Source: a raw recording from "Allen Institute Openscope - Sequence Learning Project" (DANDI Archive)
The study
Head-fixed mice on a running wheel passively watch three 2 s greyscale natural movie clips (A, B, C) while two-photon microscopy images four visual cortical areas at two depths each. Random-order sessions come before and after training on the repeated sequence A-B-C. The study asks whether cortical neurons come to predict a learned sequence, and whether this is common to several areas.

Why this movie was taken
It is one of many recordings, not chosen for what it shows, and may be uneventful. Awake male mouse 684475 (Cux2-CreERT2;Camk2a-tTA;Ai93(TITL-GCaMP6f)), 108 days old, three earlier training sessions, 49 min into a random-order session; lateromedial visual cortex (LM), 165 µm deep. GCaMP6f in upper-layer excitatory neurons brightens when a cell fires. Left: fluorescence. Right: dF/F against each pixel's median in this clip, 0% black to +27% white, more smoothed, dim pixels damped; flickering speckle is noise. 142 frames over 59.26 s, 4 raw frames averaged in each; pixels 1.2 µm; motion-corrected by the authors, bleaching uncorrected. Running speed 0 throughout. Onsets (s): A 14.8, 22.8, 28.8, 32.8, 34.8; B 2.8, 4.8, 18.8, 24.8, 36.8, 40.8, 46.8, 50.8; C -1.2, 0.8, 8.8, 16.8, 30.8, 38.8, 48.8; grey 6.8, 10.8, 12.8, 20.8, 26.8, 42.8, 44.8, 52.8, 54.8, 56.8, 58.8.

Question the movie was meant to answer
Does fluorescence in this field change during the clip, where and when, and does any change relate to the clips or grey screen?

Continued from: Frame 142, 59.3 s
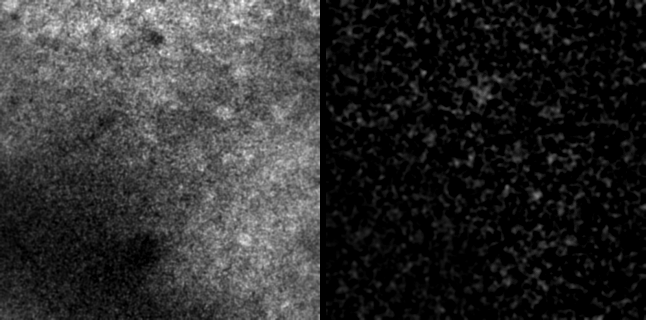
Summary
Layer 2/3 pyramidal neurons in LM combine visual input from V1 and other areas with local activity. When one spikes, calcium enters and GCaMP6f brightens, then dims over several tenths of a second or more. Over this minute, the stationary mouse's neurons fired sparsely, singly or in small groups, against near silence (0.0, 24.4 s). One ensemble recurred in A: a field-edge source early, then a cell on the opposite side, then a bright edge cell, an upper cell and the edge cell's neighbor (15.1–16.4, 29.0–30.3, 33.6–36.1 s), with only part of it in the second A (23.1–24.0 s). Another recurred late in B, led by a different edge cell (4.2, 6.3, 38.2, 42.0, 47.9, 52.1 s). A dim-region cell rose late in every C. Groups also switched on around a B-to-grey change (6.7–7.1 s) and a C-to-grey change (10.9 s). Prolonged grey was quieter, with isolated bursts at 54.2 and 58.4 s. Weak neuropil rises came and went, perhaps shared input.

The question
Yes, in large part. Fluorescence changes in scattered soma-sized sources lasting about half a second to a second, and many repeat at the same site, within about 2 to 3 µm, and the same moment of a clip. One cell fires 0.6–0.9 s into all five As, the bright A cell about 1 s into four and weakly in the other, the late-B edge cell in six of eight Bs, and the dim-region cell 1.2–1.7 s into all seven Cs, weakly in one. Between non-consecutive showings, population patterns correlate at 0.43 for A, 0.14 for B and 0.18 for C, against about -0.04 when clip labels are shuffled (p < 0.001). Grey evokes no reliable response: two cells repeat in the first two changes to grey, but 44.1, 45.4 and 46.7 s are quiet. Strength and membership vary, one minute gives few repeats, and this clip cannot test sequence learning.

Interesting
First, A recruits its cells in order over about 1.2 s. Neurons may be tuned to successive movie features, or pass activity along local connections. Confidence in the order is moderate; rearranging A's scenes would separate the two.

Second, late-B membership changes: the upper cell fires in the middle four Bs only, while the edge cell skips two of them. In V1, movie responses keep their timing while their strength varies [PMC8397750]. Confidence is moderate; many more Bs with pupil tracking would show whether arousal sets the gain.

Third, after the first two changes to grey, a cell just outside the dim region lights within 0.5 s and a margin cell about 1 s in (7.1–8.0, 11.3–11.8 s); the margin cell does not do so after later changes. This could be an offset response that adapts, or chance. Confidence is low; repeated clip-to-grey changes would test it.

